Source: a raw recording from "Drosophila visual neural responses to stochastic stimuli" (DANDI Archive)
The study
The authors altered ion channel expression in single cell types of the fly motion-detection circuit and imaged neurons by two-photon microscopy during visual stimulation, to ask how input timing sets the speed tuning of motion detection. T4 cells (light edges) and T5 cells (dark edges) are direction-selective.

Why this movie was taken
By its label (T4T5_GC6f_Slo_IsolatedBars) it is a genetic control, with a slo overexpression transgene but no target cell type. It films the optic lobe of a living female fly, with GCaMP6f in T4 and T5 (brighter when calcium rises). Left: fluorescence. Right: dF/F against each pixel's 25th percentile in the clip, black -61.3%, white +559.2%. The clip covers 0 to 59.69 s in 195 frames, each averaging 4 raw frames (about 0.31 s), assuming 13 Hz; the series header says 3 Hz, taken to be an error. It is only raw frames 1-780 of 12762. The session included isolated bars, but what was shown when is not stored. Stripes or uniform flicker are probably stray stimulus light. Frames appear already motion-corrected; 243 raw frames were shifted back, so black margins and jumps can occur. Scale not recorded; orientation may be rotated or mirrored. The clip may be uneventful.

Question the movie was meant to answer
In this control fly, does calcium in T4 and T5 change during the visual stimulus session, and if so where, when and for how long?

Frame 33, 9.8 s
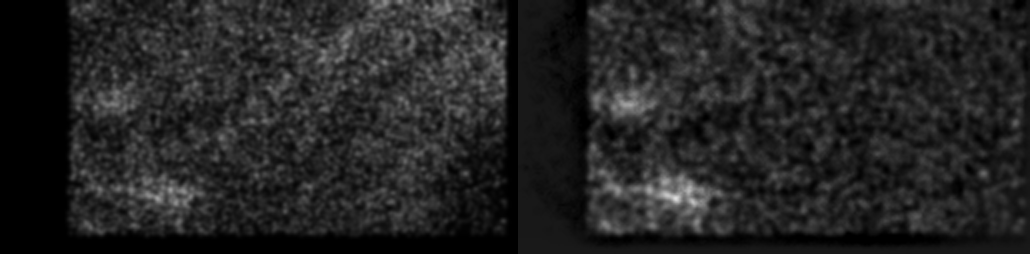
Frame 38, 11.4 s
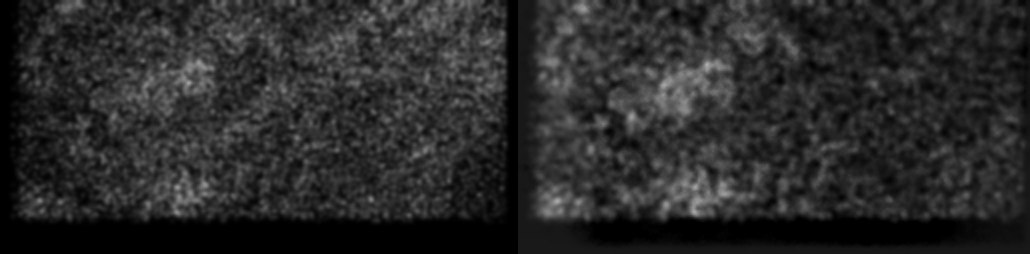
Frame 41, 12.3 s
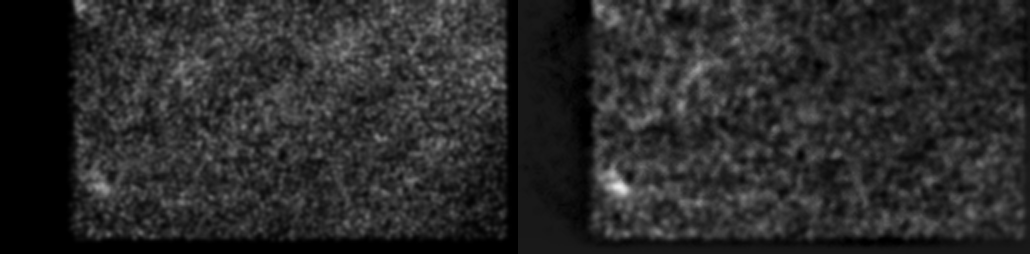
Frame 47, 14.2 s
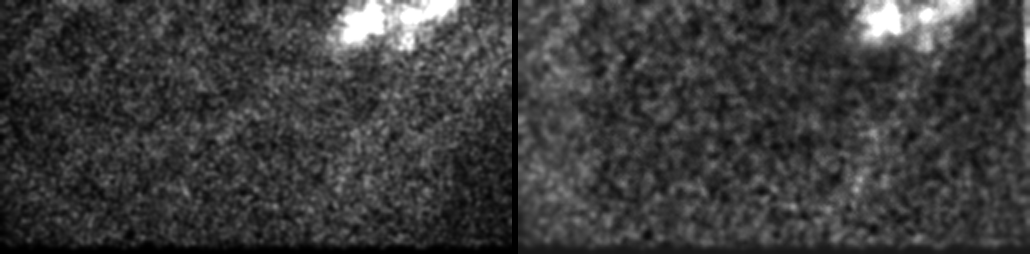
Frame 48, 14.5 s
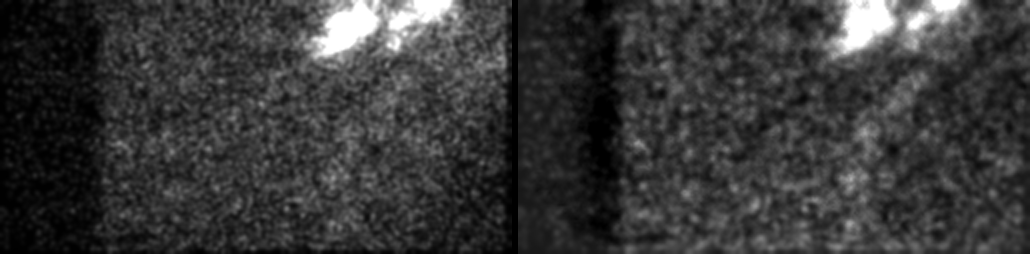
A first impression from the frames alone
The opening response sequence recurs about 49 s later at the same sites, in the same order and with a similar lag. Seen: at 8.6-10.8 s and 58.2-59.7 s a curved strand appears below the band, gathers into an inward patch, and an upper arc follows roughly 0.6-0.9 s after the strand. The lower patch lies at almost the same place at 10.2 and 59.4 s. Inference: one stimulus drove the same columns twice. The repeated lag argues against the pair being simply dendrites and axon terminals of the same cells, which should rise together at this sampling. It suggests two cell groups reached in turn. A sharp prediction follows: the very strong paired lobes of 13.5 s should return near 63 s, just after the clip ends.

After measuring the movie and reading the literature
A repeated visual stimulus re-evokes one spatial response
The same patches of motion-detecting nerve cells lit up twice, about 49 seconds apart, very probably because the fly was shown the same stimulus twice, as five other flies also repeat their own response at that interval.

T4 and T5 are retinotopic motion detectors, so a stimulus crossing the eye should light a trail of neurites, and showing it again should light the same trail. That is the best reading of this clip. The stimulus log is missing and the reader's sharp test, lobes returning near 63 s, lies outside every decoded clip, so the cause is inferred.

At 8.6-10.8 s and again from 58 s a strand brightens, a lower patch forms at nearly the same place, and an upper arc brightens: 2 of 2 presentations, the second truncated. The last six frames match best 48.6 s earlier, r 0.53 against 0.35 elsewhere, after stray light is removed additively. The frames are not copies, and averaging four raw frames cannot make a 49 s recurrence.

All 6 of 6 flies match themselves best at 48.6-48.9 s. The half-period alternative, about 25 s earlier, is nearly as good in one fly (0.67 against 0.70), close in another (0.64 against 0.77) and weaker in the rest. Amplitude maps favour the 49 s pair in 6 of 6 flies. The background rises equally in dark corner and tissue, so it is an additive pedestal, probably screen light; it follows the same time course in 4 of 5 other flies, but not in rec_15982704. Two alternating 24.6 s cycles, perhaps a bright front sweeping in opposite directions, fit this.

Order and lag are less secure. The mid arc follows the lower patch by 0.73 and 0.74 s by one measure, but by 0.61 and 0.93 s with stray light removed. The left arc breaks the pattern: it rises after the lower patch in the first event but with it in the last, and was in view both times. Onset ranks correlate only 0.44, and in four of six flies the control pair correlates too.

The reader's mechanistic step fails. A lag argues against dendrites and terminals of the same cells only if the two sites are known to be the same columns, which was not tested. T4 and T5 neurites lie in separate, retinotopically ordered neuropils, so non-corresponding positions will differ in time. Two cell groups remain possible but are not shown.

The nearest paper opened, PMC10522332, labels T4 and T5 regions by responses to light and dark edges and averages over trials. The source paper could not be read. The recurrence is real and ordinary: very probably repeated presentation of one stimulus.

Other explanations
1. Spontaneous or internally timed recurrence: improbable, since 6 of 6 flies recur at the same lag from recording start. 2%.

2. Artefact of motion correction, spliced frames, projection or averaging: the late event has no left margin and the frames are not copies. Averaging 4 raw frames blurs timing to 0.31 s and cannot create a 49 s recurrence. Margins hide x below ~65 in frames 30-33. The excerpt end truncates event 3. 1% for the recurrence.

3. Stray light mistaken for calcium: true of the uniform pedestal, but the spatial match survives its additive removal. 2% for the patches.

4. Two cell groups reached in turn (the reader's inference): not excluded. About 30%.

5. Dendrites and axon terminals, or neighbouring columns, of overlapping cells, with sites compared at non-corresponding retinotopic positions: about 45%. The left arc's early start in event 3 fits a spread along both structures, but its later rise in event 1 does not fit neatly. The remaining quarter is open. The test needed, column-matched positions and neuropil identity, cannot be run here.

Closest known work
Nearest: PMC10522332 (opened, passages): two-photon imaging at 6-13 Hz, 930 nm; T4 or T5 ROIs identified from responses to light versus dark edges, and responses averaged over trials of each stimulus. Same: repeated stimuli drive T4/T5. Differs: another question, no timed sequence like this, and it says filters blocked stimulus light. What is left as new: nothing of biological substance, only the ~49 s period and stray-light clock in these files.

PMC5582866 (opened, passages): ON and OFF edges drive T4/T5 in lobula plate layers; repeated stimuli; retinotopic neuropils. No paired-site lag.

PMC5047565 (opened, passages): topographic maps of T4/T5 terminals for directions of gratings.

PMC6797552 (opened, passages): T4 links medulla and lobula plate, T5 lobula and lobula plate, with ordered retinotopy. Anatomy only.

PMC13211874 (opened, passages): T4/T5 terminal ROIs; edges in eight directions shown to C2 and C3.

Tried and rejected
Frame shuffle and reversal had no power to test order. The mean diagonal of the raw correlation matrix shows no clear peak near 49 s, because background and margins dominate. The p97 trace aligns across flies best at 3 frames, not 0. The p97 trace of rec_15982397 autocorrelates only 0.16 at 49.2 s and the median trace of rec_15982704 only 0.47, with its peak at 36.6 s. Median-subtracted dF/F could let the pedestal inflate the match, so it was repeated with additive removal: the match survived. My earlier claim that margins hid the left arc in event 1 was too strong and is withdrawn for x above ~65. The 63 s prediction was not testable.

